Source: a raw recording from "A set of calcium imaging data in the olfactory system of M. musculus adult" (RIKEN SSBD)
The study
In vivo two-photon GCaMP imaging of the adult mouse olfactory system, covering sensory neuron cell bodies, their axon terminals in glomeruli, and mitral/tufted cells. The collection was made to compare activity during nasal airflow (natural breathing, artificial sniffing or continuous flow) and during odors at several dilutions.

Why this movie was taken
It is trial 1 at airflow rate 200 (probably mL/min) in field posterior1; the same field was also recorded in repeat trials and at rates 100 and 300. GCaMP (variant not recorded) reports calcium in mitral/tufted cell dendrites in glomeruli. Both panels show the same 509 x 509 µm field, 1.99 µm per pixel. Left: fluorescence in gray, fixed contrast. Right: dF/F against the mean of 0-9 s; black no change, red +30%, yellow +80%, white +150% or more, blue -25%, cyan -50%. There are 104 frames, 0.429 s apart, from 0.0 to 44.2 s, with a 3-frame running mean. Stimulus times were not recorded; an onset near 13 s is only inferred from sampled trials of the series, and the offset is unknown. There is no motion or bleaching correction. Single sniffs cannot be resolved, and fast flicker or banding may be aliasing.

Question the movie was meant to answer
Does glomerular dendritic calcium change during nasal airflow at this rate, and if so where, when and in which direction?

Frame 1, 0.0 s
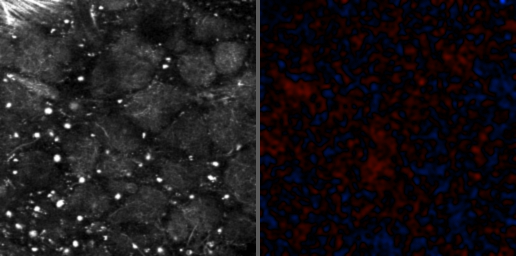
The field is the glomerular layer of the olfactory bulb, where mitral and tufted cells spread their apical dendritic tufts into rounded compartments roughly 50 to 120 µm across, visible here as dim GCaMP-filled domains separated by darker borders. From other work, each glomerulus collects axons from sensory neurons expressing one odorant receptor. Their glutamate depolarizes the tufts directly and through external tufted cells, and calcium enters through NMDA receptors and voltage-gated channels. Periglomerular and short-axon cells restrain this drive within and between glomeruli. Many sensory neurons also respond to the mechanical push of air, so airflow alone can reach the bulb, and the trial asks which glomeruli it excites and which it suppresses.

For now the tufts are near their resting calcium. The dF/F map shows mostly fine-grained scatter around baseline, with a few faintly raised patches, one in the central glomeruli, and slightly lowered ones elsewhere. No glomerulus stands out as a filled, sharply bounded unit. The weak patches could be spontaneous or breathing-linked activity, but small tissue movement or slow drift within the reference period would look similar. The compact bright spots hold steady fluorescence of unknown origin, perhaps autofluorescent, and should not be read as active cells.

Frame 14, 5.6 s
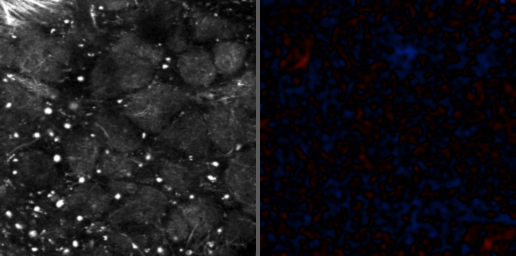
The mitral and tufted cell tufts stay near resting calcium, with no sustained response in any glomerulus. The weakly raised central patch noted at the start is gone within a second, so it was a brief fluctuation rather than a persistently active unit. Since then, faint rises and dips have appeared in different places, mostly lasting a second or two and staying well below the +30% mark.

The upper edge of the large glomerulus in the upper middle is slightly raised at about 2-4 s and slightly lowered by 5.6 s. A patch in the upper-left glomerulus goes the other way. This could be spontaneous bursting, perhaps from external tufted cells, or breathing-driven input sampled too slowly to follow. But the patches cover only parts of glomeruli, and some form thin streaks, so slight tissue movement is an equally good explanation. This wandering variation sets the background that any airflow response must exceed.

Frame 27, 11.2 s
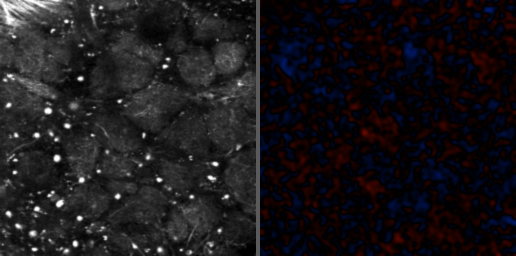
The mitral and tufted cell tufts still show no sustained response, but some of their weak fluctuations now follow glomerular boundaries. At about 8.6 s the small round glomerulus at the upper right rises across most of its area, fades within a second, then is faintly raised again by 11.2 s. A glomerulus at the lower right dips at 6.4 s, rises at 7.3 s and is low again by 9.4 s, when many other glomeruli are also slightly lowered. By 10.3-11.2 s a central glomerulus and a small one below it are weakly raised, while the upper-left glomerulus has shifted from raised to lowered.

This weakens my earlier view that movement explains the patches equally well, at least for those that fill a glomerulus. Tufts sharing one glomerulus receive common input and are electrically coupled, so they could fluctuate together, probably through spontaneous bursting or undersampled breathing drive. All stay below about +30%, before the inferred airflow onset.

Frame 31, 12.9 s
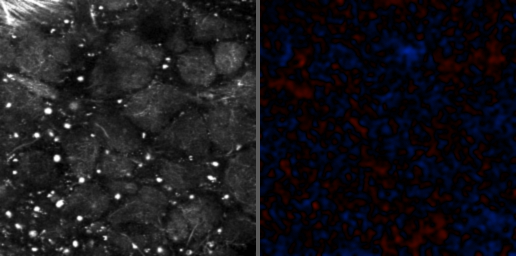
The mitral and tufted tufts keep producing short, weak calcium rises that move between glomeruli, with no sustained airflow response by 12.9 s. As the central glomerulus fades, an oval one to its lower left rises at 11.6-12.0 s and falls back by 12.9 s. Two neighbouring lower-right glomeruli rise over about the same period, peak near 12.0-12.4 s and decline, although part of one is still raised. By 12.9 s the paired round glomeruli at the upper right are faintly raised again.

These units rise at different times, which suggests locally generated bursts or differently timed breathing input more than one shared drive. The sequence is too weak to call a travelling wave. Calcium stays lowered at the upper edge of the large upper-middle glomerulus throughout, and near the lower-right corner. Local inhibition is possible, but slow tissue drift could also do this. The late rise along the fibrous streak at the left is similarly ambiguous.

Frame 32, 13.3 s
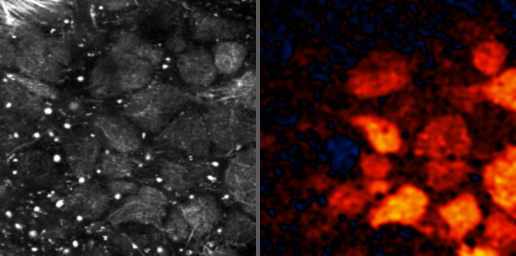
Mitral and tufted tufts in many glomeruli now take up calcium almost together, the first strong response of the trial. Within one frame interval, whole glomeruli light up to sharp borders. The strongest, roughly +50-80%, are the elongated central glomerulus, two large ones below it and those along the right edge. Others reach only about +20-30%, including the central-right one and the large upper-middle one. The sharp borders and steady bright spots rule out tissue movement as the main cause.

The timing fits the inferred airflow onset, so sensory neurons probably deliver a synchronous glutamate volley, perhaps through mechanical sensitivity; in rats, nasal airflow without odor also drives mitral/tufted firing [PMC3027679]. Frame averaging blurs the exact start and may understate the rise. The response is selective: the right member of the upper-right pair rises well above its neighbour, and upper-left glomeruli barely change. The glomerulus left of the active central group, weakly raised about a second earlier, slips to about -6% as a unit. In the three repeat trials it does not drop at this moment, so an immediate lateral inhibition is only one reading; the end of its own fluctuation or reduced excitatory drive could also explain it.

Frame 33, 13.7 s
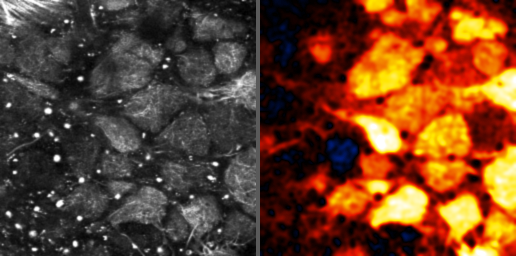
The airflow response spreads into more glomeruli while calcium keeps climbing in those already active. The elongated central glomerulus and the large one below it now reach about +120-150%. The large upper-middle glomerulus fills to about +60-80%, and its lower neighbour and several at the top edge rise from near baseline. Their lag is at most about one frame. Weaker or slower sensory drive could cause it, but in two of three repeat trials the upper-middle and top-right units already rise with the first glomeruli, so the moment at which the scan line meets the onset probably explains much of it.

Rise sizes differ locally: the small glomerulus below the elongated one reaches only about +45%, a third of its neighbour's level, perhaps through weaker input or feedback inhibition. At the upper right, the left member of the pair has joined more weakly, while the unit right of the strongly active central-right glomerulus barely responds, so excitation respects glomerular borders. The left glomerulus stays slightly below baseline without clearly deepening, although excitation around it has grown. That argues against inhibition simply scaling with neighbouring activity.

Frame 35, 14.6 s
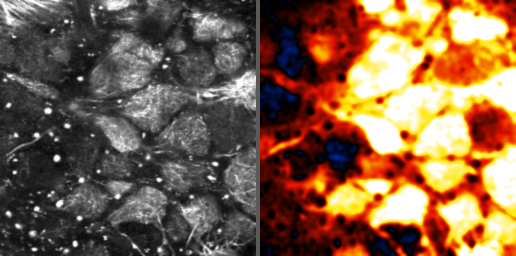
Calcium keeps building in most mitral and tufted tufts, and most responding glomeruli now reach or approach +150%, where the map saturates and hides their peaks. The large upper-middle glomerulus and its lower neighbour catch up with the early leaders. A single step smoothed over three frames should be nearly complete by 14.2 s, so the further rise by 14.6 s suggests continued sensory drive, recurrent excitation or slow GCaMP kinetics.

Two weaker responders already turn round. The small glomerulus below the elongated one peaks near +57% at 14.2 s and falls to about +45%, and a small round unit between the large lower glomerulus and its lower-right neighbour falls from about +30% to +16%. Inhibition may already be overtaking their drive, or their input may be brief.

Thin processes converging on the tapered end of the elongated central glomerulus also brighten, as does the fibre at the far left; these are probably mitral/tufted dendrites carrying calcium beyond the tufts. The left member of the upper-right pair and the unit beside the central-right glomerulus stay far below their neighbours. The left glomerulus does not deepen, but two regions near the upper-left edge fall further below baseline, through delayed inhibition, reduced input or drift.

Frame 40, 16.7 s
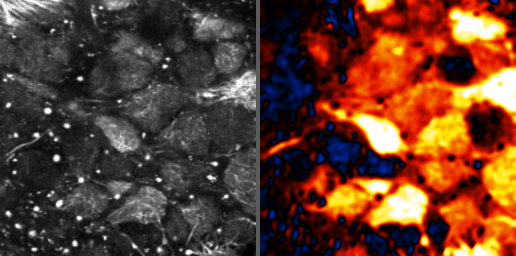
The airflow response splits into transient and sustained glomeruli as calcium leaves some mitral/tufted tufts much faster than others. The large upper-middle glomerulus and its lower neighbour fall to roughly +40-50%, and so does the early-responding lower-right one. The elongated glomerulus and the late-starting top-right one stay saturated or nearly so, with the large lower one close behind, so early onset does not predict a long response. Shared GCaMP kinetics alone would not readily give such different courses; sensory adaptation or growing inhibition probably differs between glomeruli.

Three weak responders reverse. The left member of the upper-right pair (from about +37%), the small glomerulus below the elongated one (about +45%) and the small round one between the lower glomeruli all reach or pass below baseline. Delayed inhibition fits, but in odor imaging suppressed mitral/tufted calcium nearly always comes with less glutamate input [PMC8059884], so lost drive fits as well. The left glomerulus deepens to about -10%.

At the lower edge one round cell body, ring-like before, climbs to about +90% as the tufts fade, probably a juxtaglomerular neuron with delayed activity. A sideways shift of about 0.7 µm also develops; it is too small to explain whole-glomerulus changes but could affect thin structures such as the upper-left streak, where the dip broadens.

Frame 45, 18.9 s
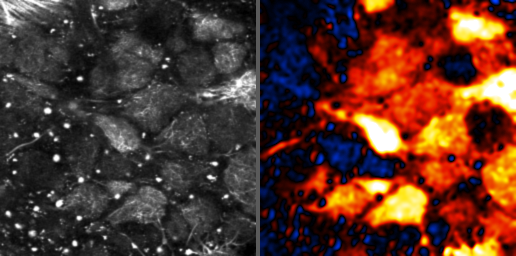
The airflow response moves from fast decay to a slow, uneven decline, with most mitral/tufted tufts still well above resting calcium. The large upper-middle glomerulus and its lower neighbour, which fell quickly before, now nearly level off around +40%. The large glomerulus below the elongated one slides out of saturation to about +105-115%, and a lower-right glomerulus loses most of its signal, from about +45% to +20%. The elongated glomerulus, the small tuft below it, parts of the top-right glomerulus and the fibrous region on the right remain at or near saturation, so several units keep a strong sustained response.

Calcium this high nearly 6 s after the rise began outlasts what typical GCaMP decay would leave after a brief volley, so sensory drive probably continues, scaled down by adaptation and presynaptic inhibition. An early flow offset is now less likely, though slow network activity could also sustain it.

Suppression holds rather than fading with the excitation: the left member of the upper-right pair dips slightly further as a unit, the left glomerulus stays near -11%, and the small round unit between the lower glomeruli stays near -10%. Sustained inhibition fits, as does lost tonic input. The upper-left dip ignores glomerular borders, so the small tissue shift or bleaching may contribute.

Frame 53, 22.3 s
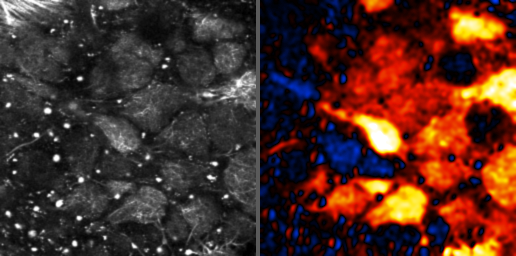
The airflow response settles into a slowly falling plateau, which suggests that sensory drive continues at a reduced level. The central-right glomerulus slips from about +70% to +50% and the large upper-middle one to about +20-25%, while the elongated glomerulus stays saturated over much of its area. The decline isn't uniform. The right-edge glomerulus falls from about +60% to +38% near 20.6 s and returns to about +60% by 22.3 s, the one below the central-right unit dips and recovers over the same period, and the large lower one bottoms out later, at about 21.4 s. Uneven input, local bursting or undersampled breathing could cause this. Partly similar undulations recur in the repeat trials, so they may belong to the evoked response rather than to free-running breathing.

The fibre at the far left loses nearly half its signal, so calcium in this probable dendrite outside the tufts fades faster than in the strongest glomeruli.

The left glomerulus, the small unit below the elongated one and the left member of the upper-right pair stay low, consistent with tonic inhibition or lost input. The upper-left dip partly recedes but remains along the fibrous streak. Bleaching alone would not reverse, so local calcium loss or a small focal shift is more likely there.

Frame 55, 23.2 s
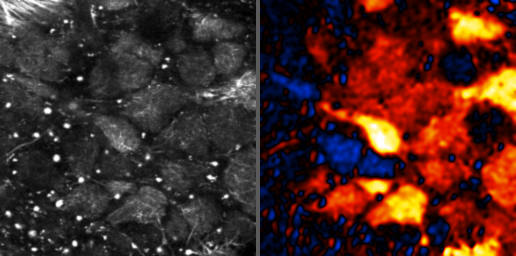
The mitral/tufted tufts lose calcium in many responding glomeruli at once, as though their shared drive weakens. The elongated glomerulus shows its first clear fall, with much of it slipping out of saturation to about +110-140%. The central-right unit drops to about +35-40%, and the one below it to about +25-35%. The right-edge and lower-right units also decline, so the recovery seen at 22.3 s was brief.

A trough in breathing-linked drive could look like this for a moment. But the same broad fall begins near 23 s in the three repeat trials of this field, which favours the end of the airflow over a chance respiratory trough, although the offset itself was not recorded. Most units still hold substantial calcium, as expected if GCaMP and calcium clearance lag behind the loss of input.

The left glomerulus and the small unit below the elongated one stay low and may deepen slightly. Inhibition that simply tracked local excitation should have eased, so slower inhibition or lost tonic input fits better. A slight focal shift could contribute to a common dip, although the top-right glomerulus barely changes.

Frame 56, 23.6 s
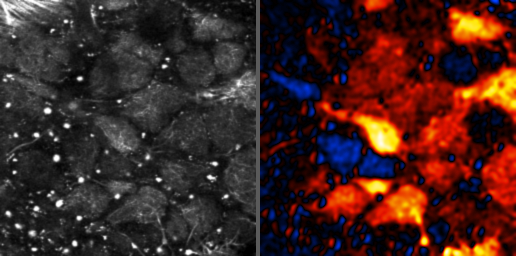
The shared loss of calcium continues in most mitral/tufted tufts, but one cell moves the other way. The large glomerulus below the elongated one falls fastest, from about +80-90% to +50-65% over most of its area. The elongated, right-edge and lower-right glomeruli also decline. Meanwhile a thin process leaving its lower corner brightens down to a small pear-shaped body roughly 10 µm across. That body was strongly raised early in the response, had sunk to about +65%, and now climbs back to about +100%, while the adjoining part of the tuft stays near +80%.

Its size, its place beside the glomerulus and its process entering the tuft fit an external tufted cell, whose cell body measures about 10 µm in mouse [PMC7782477]. It probably fires again while its glomerular partners quieten. The opposite changes within one glomerulus argue against a uniform focal change, and the same cell re-brightens at the same moment in the three repeat trials, so this looks locked to the falling drive rather than a chance burst.

Shared drive has weakened further, as expected if airflow has ended, though a respiratory trough remains possible in this trial alone. The suppressed left and small central units still show no rebound, and the upper-left streak stays low.

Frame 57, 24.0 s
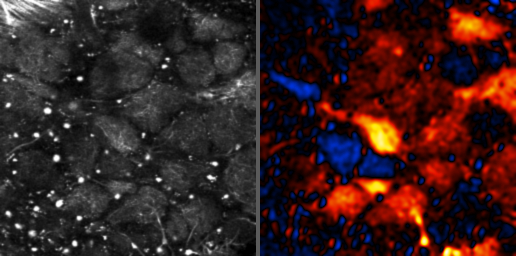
The mitral/tufted tufts now lose calcium quickly and almost everywhere, as expected if their shared airflow drive has dropped sharply. The right-edge glomerulus roughly halves in one frame, from about +30% to +15%. The large glomerulus below the elongated one falls to about +30-40%, and the elongated one to about +90-110%. The strong top-right glomerulus, nearly steady until 23.2 s, has lost almost half its signal since. Flow offset about 10 s after onset is now the likelier explanation, with GCaMP unbinding and calcium extrusion setting the decay. A deep respiratory trough would have to reverse soon.

The small cell at the large glomerulus's lower corner goes on gaining calcium, its body reaching about +115% as the surrounding tuft dims, which supports separate activity. The small tuft just above that glomerulus also loses calcium, but slowly, to about +85%.

The lower-right glomerulus slips slightly below baseline in places, perhaps from inhibition outlasting excitation, or from bleaching. The suppressed left and small central units still show no rebound, so their suppression may end more slowly than the drive.

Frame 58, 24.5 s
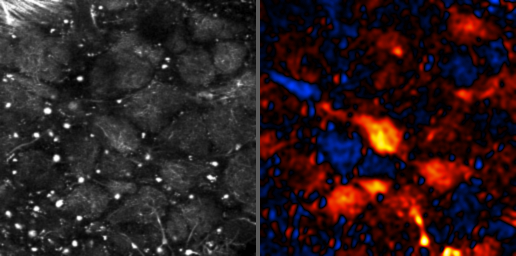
The mitral and tufted tufts keep losing calcium, but at very different speeds. The strong top-right glomerulus falls from about +50-80% to +25-40%, and the fibrous region along the right side below it loses roughly half its signal. The large upper-middle glomerulus's lower neighbour reaches baseline in places. No broad rebound appears, so flow offset gains over a respiratory trough. The elongated glomerulus declines more slowly, to about +60-90%, probably because its higher calcium takes longer to clear or local bursting persists.

The glomerulus below the central-right unit instead rises as a whole to about +30-40%, perhaps through an external tufted burst or release from inhibition. The active corner process also persists.

The suppressed left and small central glomeruli become slightly shallower and patchier, a first hint that their suppression is lifting. Meanwhile, the once-excited right member of the upper-right pair extends further below baseline, suggesting inhibition outlasts excitation there, though bleaching could contribute.

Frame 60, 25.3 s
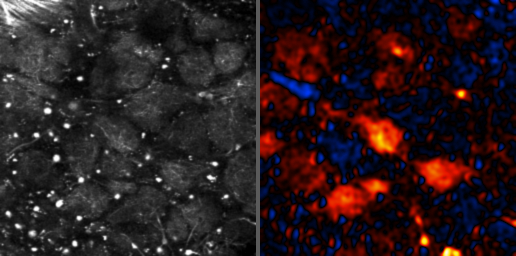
The airflow response now gives way to release from suppression, while most excited mitral/tufted tufts keep losing calcium. The suppressed small central glomerulus returns close to baseline, and the left one and the left member of the upper-right pair become shallower. The upper-left glomeruli, which dipped during the response, rise in steps to about +15-20%, and a left-edge unit reaches about +30%. Loss of airflow-driven inhibition, or returning tonic input, would explain these changes and strengthens the case for flow offset.

The strong top-right glomerulus falls to about +10-15%, and the central-right unit returns to baseline, slightly below in places. The elongated one drops only to about +45-65%, but the glomerulus below the central-right unit holds near +35-40%, so local activity probably persists there.

The corner process now dims too, especially nearer its tuft, as its burst wanes. A compact spot in the right-hand fibrous region brightens to about +80% as its surroundings fade; an active process or a small focal shift could cause this.

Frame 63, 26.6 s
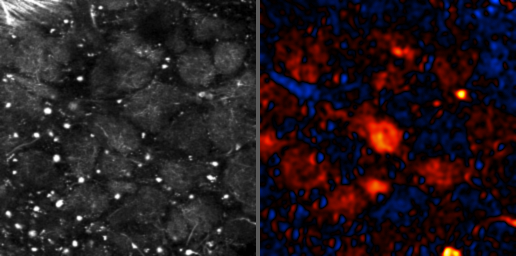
The excited and suppressed mitral/tufted tufts now swap sign, as expected if airflow drive has ended but inhibition or reduced input persists in the once-active glomeruli. The large glomerulus below the elongated one passes from near baseline to about -6 to -10% across most of its area, and the central-right unit also settles slightly below baseline. Calcium clearance alone would stop at baseline, so inhibition outlasting excitation, lost tonic input or bleaching must add to it. The left member of the upper-right pair does the opposite, rising from below baseline to slightly above it, and the suppressed left glomerulus returns nearly to baseline. Field-wide bleaching cannot explain these rises.

The glomerulus below the central-right unit halves to about +15-20%, so its late local activity fades for now. The elongated one falls only slowly, and the small tuft below it stays near +40%, through slow clearance or continuing local activity. The cell at the large glomerulus's corner goes quiet over about a second, from about +90% to under +10%. The round cell body at the lower edge instead stays near +90%, long after most tufts have quietened. A curved fibre at the lower-right edge brightens along more of its length, perhaps another active dendrite or a slight focal shift.

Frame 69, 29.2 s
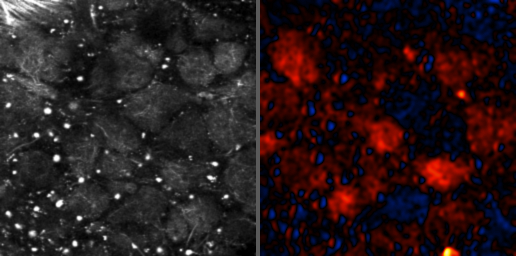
The mitral/tufted tufts settle into a new, uneven pattern as the airflow response fades, with calcium rising again in some glomeruli. The left member of the upper-right pair, suppressed during airflow, overshoots to about +10-15%, then eases slightly by 29.2 s. The upper-left glomerulus climbs to about +20%. Rebound after inhibition fits these, probably through intrinsic currents of external tufted cells. The unit beside the central-right glomerulus, which barely responded to airflow and was not clearly suppressed, also rises to about +10%, so renewed tonic or breathing-linked input is possible too. The strongly excited right-edge glomerulus stays at baseline.

The glomerulus below the central-right unit climbs back to about +30%, so local activity resumes there. The elongated glomerulus continues its slow decay to about +20%, and the small tuft below it largely quietens. The round cell body at the lower edge holds near +90% until about 28.7 s and only then starts to lose calcium, outlasting the broad fall by about 5 s.

The large glomerulus below the elongated one remains under baseline, consistent with lasting inhibition or lost input. The upper-left streak's dip disappears as the curved lower-right fibre and later the compact spot dim. This argues against bleaching of the streak, though a small focal shift reversing could contribute.

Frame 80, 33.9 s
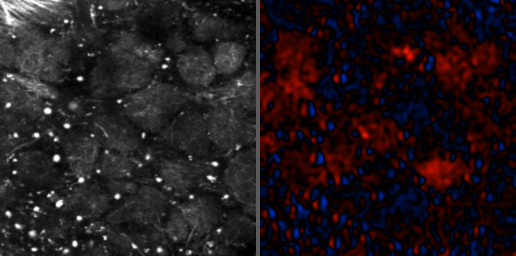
The mitral/tufted network drifts back toward weak, unsynchronized activity like that before the airflow. The elongated glomerulus holds just under +20% until 30.9 s, then drops within about a second to below +10%, ending its long tail. By 33.9 s a thin process along its border with the left glomerulus stays brighter than its surroundings, probably one active dendrite. The glomerulus below the central-right unit dips at 30.9 s, climbs back to about +30% at 32-33 s, then eases again. Simple calcium clearance can't produce that rebound, so local bursts or breathing-linked input probably drive it. The left glomerulus, suppressed during airflow, now sits at about +10-13%.

Inhibition or lost input eases too. The large glomerulus below the elongated one stays under baseline until about 32 s, then becomes shallower and patchier. The right member of the upper-right pair, earlier below baseline, ends slightly above it. Its recovery argues against bleaching as the main cause of its dip, though drift remains possible. The curved lower-right fibre flares at 30-31.7 s and goes quiet. The round cell body at the lower edge ends its long activation, falling from about +80% at 29.6 s to near baseline by 33.9 s.

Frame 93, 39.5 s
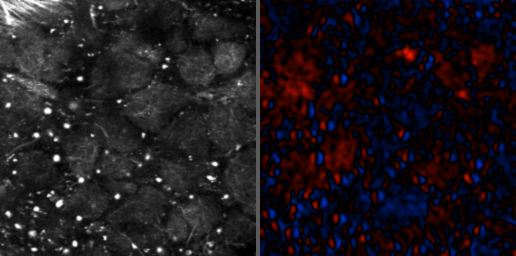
The mitral/tufted tufts now show only weak, glomerulus-by-glomerulus activity, with no second shared airflow response. The left glomerulus, suppressed during airflow and already raised for several seconds, climbs as a unit to about +15-20% by 34.8-35.2 s, wavers, peaks again at 37.3-37.8 s, then falls to about +10%. This glomerulus is also raised after the airflow response in the three repeat trials, so a slow overshoot following suppression is likely, with irregular spontaneous or breathing-linked activity riding on it. The glomerulus below the central-right unit stays near +15-20% until 38.6 s, then drops to about +5% within a second, on its own schedule.

The thin process on the border between the elongated and left glomeruli flares to about +40% at 34.3-34.8 s and is quiet by 36.9 s. The elongated tuft stays near baseline, but the left glomerulus rises at the same time, so the process may belong to a cell of either one. Brief activity of a single cell still fits best.

The large glomerulus below the elongated one is below baseline again from 34.8 s, so its recovery at 33.9 s was only partial. Lasting inhibition or lost tonic input remains possible, but at this late stage local bleaching or focal drift is harder to exclude.

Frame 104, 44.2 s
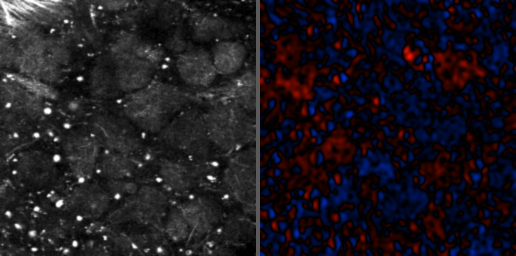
The mitral/tufted tufts end the trial with weak, differently timed activity and no second shared response. The left glomerulus reaches about +12% near 41.2 s, fades by 42.1 s, peaks again near +17% at 43.3 s and falls by 44.2 s. While it fades, the upper-right pair is raised together at about +10%, and the glomerulus below the central-right unit, quiet at 40.3 s, is active again. Separate timing favours local external tufted bursts, although undersampled breathing with different phases remains possible. The small glomerulus below the elongated one drops below baseline as a unit by 44.2 s, so it can dip without a strong airflow response.

The large glomerulus below the elongated one stays slightly low. Bright spots still show the paired gains and losses left by the roughly 1 µm sideways shift that developed early in the response and has stayed nearly constant since. A constant shift could add a fixed offset at fine edges, but it would not readily lower a whole glomerulus, so residual inhibition, lost tonic input or local bleaching remain the candidates for this dip.

Overall, this trial shows widespread excitation from about 13.3 s with local suppression, adaptation and sign reversal after the likely offset. The same sequence in repeat trials supports an airflow cause, but proof needs the stimulus log.

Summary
Mitral and tufted cells gather sensory input through apical tufts within glomeruli, where local interneurons restrain it; GCaMP reports the resulting dendritic calcium. From 0 to 12.9 s, tufts showed only weak, differently timed fluctuations. At 13.3 s many glomeruli rose almost together, and by 14.6 s most responders reached or approached +150%, where the map saturates. Drive probably came from sensory neurons.

By 16.7 s responses had diverged: the large upper-middle and lower-right glomeruli decayed quickly, while the elongated central one stayed saturated until about 22 s. Three weak responders reversed to or below baseline and the left glomerulus sank to about -10%, through delayed inhibition or lost input. Calcium fell broadly from about 23 s and steeply by 24.0 s, as expected if airflow ended. Some excited glomeruli then dipped below baseline by 26.6 s, while suppressed ones recovered or overshot. One cell body at the lower edge stayed near +90% from 16.7 to 28.7 s. Weak, glomerulus-specific activity continued to 44.2 s, with no second shared response.

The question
The movie largely answers this. Glomerular dendritic calcium clearly changes in both directions. Excitation dominates across the centre, top and right of the field from 13.3 s, peaks around 14.6 s and declines unevenly until about 24-26 s (13.7 and 23.2 s show it). Suppression affects the left glomerulus, the small unit below the elongated one, the left member of the upper-right pair and a small round unit between the lower glomeruli by 16.7-18 s; all are low at 23.2 s. The 0.0 and 44.2 s frames show the weak background.

Three repeat trials at this rate show the same onset, the same suppressed glomeruli and the same fall near 23-24 s. One trial each at rates 100 and 300 has the same timing, with the sustained part of the right-edge response smaller at 100 (about +11%) and larger at 300 (about +76%) than at 200 (+36 to +53%). This supports an airflow cause, but stimulus times are missing, single trials cannot establish rate dependence, and breathing cannot be resolved. A sideways shift of about 1 µm and bleaching may affect weak late dips.

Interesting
1. The small glomerulus below the elongated one is excited to about +57% at 14.2 s but suppressed from 16.7 to 23.2 s, and does so in every repeat. Feedforward inhibition may overtake weak sensory drive, but odor-suppressed mitral/tufted calcium is nearly always matched by reduced glutamate [PMC8059884], so the drive itself may fall. The reversal is clear, its mechanism uncertain. Image glutamate and calcium in the same tufts, then silence periglomerular or short-axon cells: persistent glutamate with abolished reversal would support inhibition.

2. A small pear-shaped cell at the lower corner of the large glomerulus, probably an external tufted cell, re-brightens from 23.2 s to about +130% at 24.5 s while that tuft dims, then fades by 26.6 s. It does this at the same time in all three repeats, so it is probably locked to the end of the airflow. Release from inhibition is one possibility. I am fairly confident of separate activity, less so of cell type. Test with sparse labelling, faster volumetric imaging and varied airflow durations.

3. The glomerulus below the central-right unit holds or regains calcium at 24-26 s as most others fall, then fluctuates. The late holding is also seen in the repeats, but the later rebounds match only loosely in time. Release from inhibition could explain the first part and local bursting the second. Trials with logged airflow and respiration would show which is locked to what.

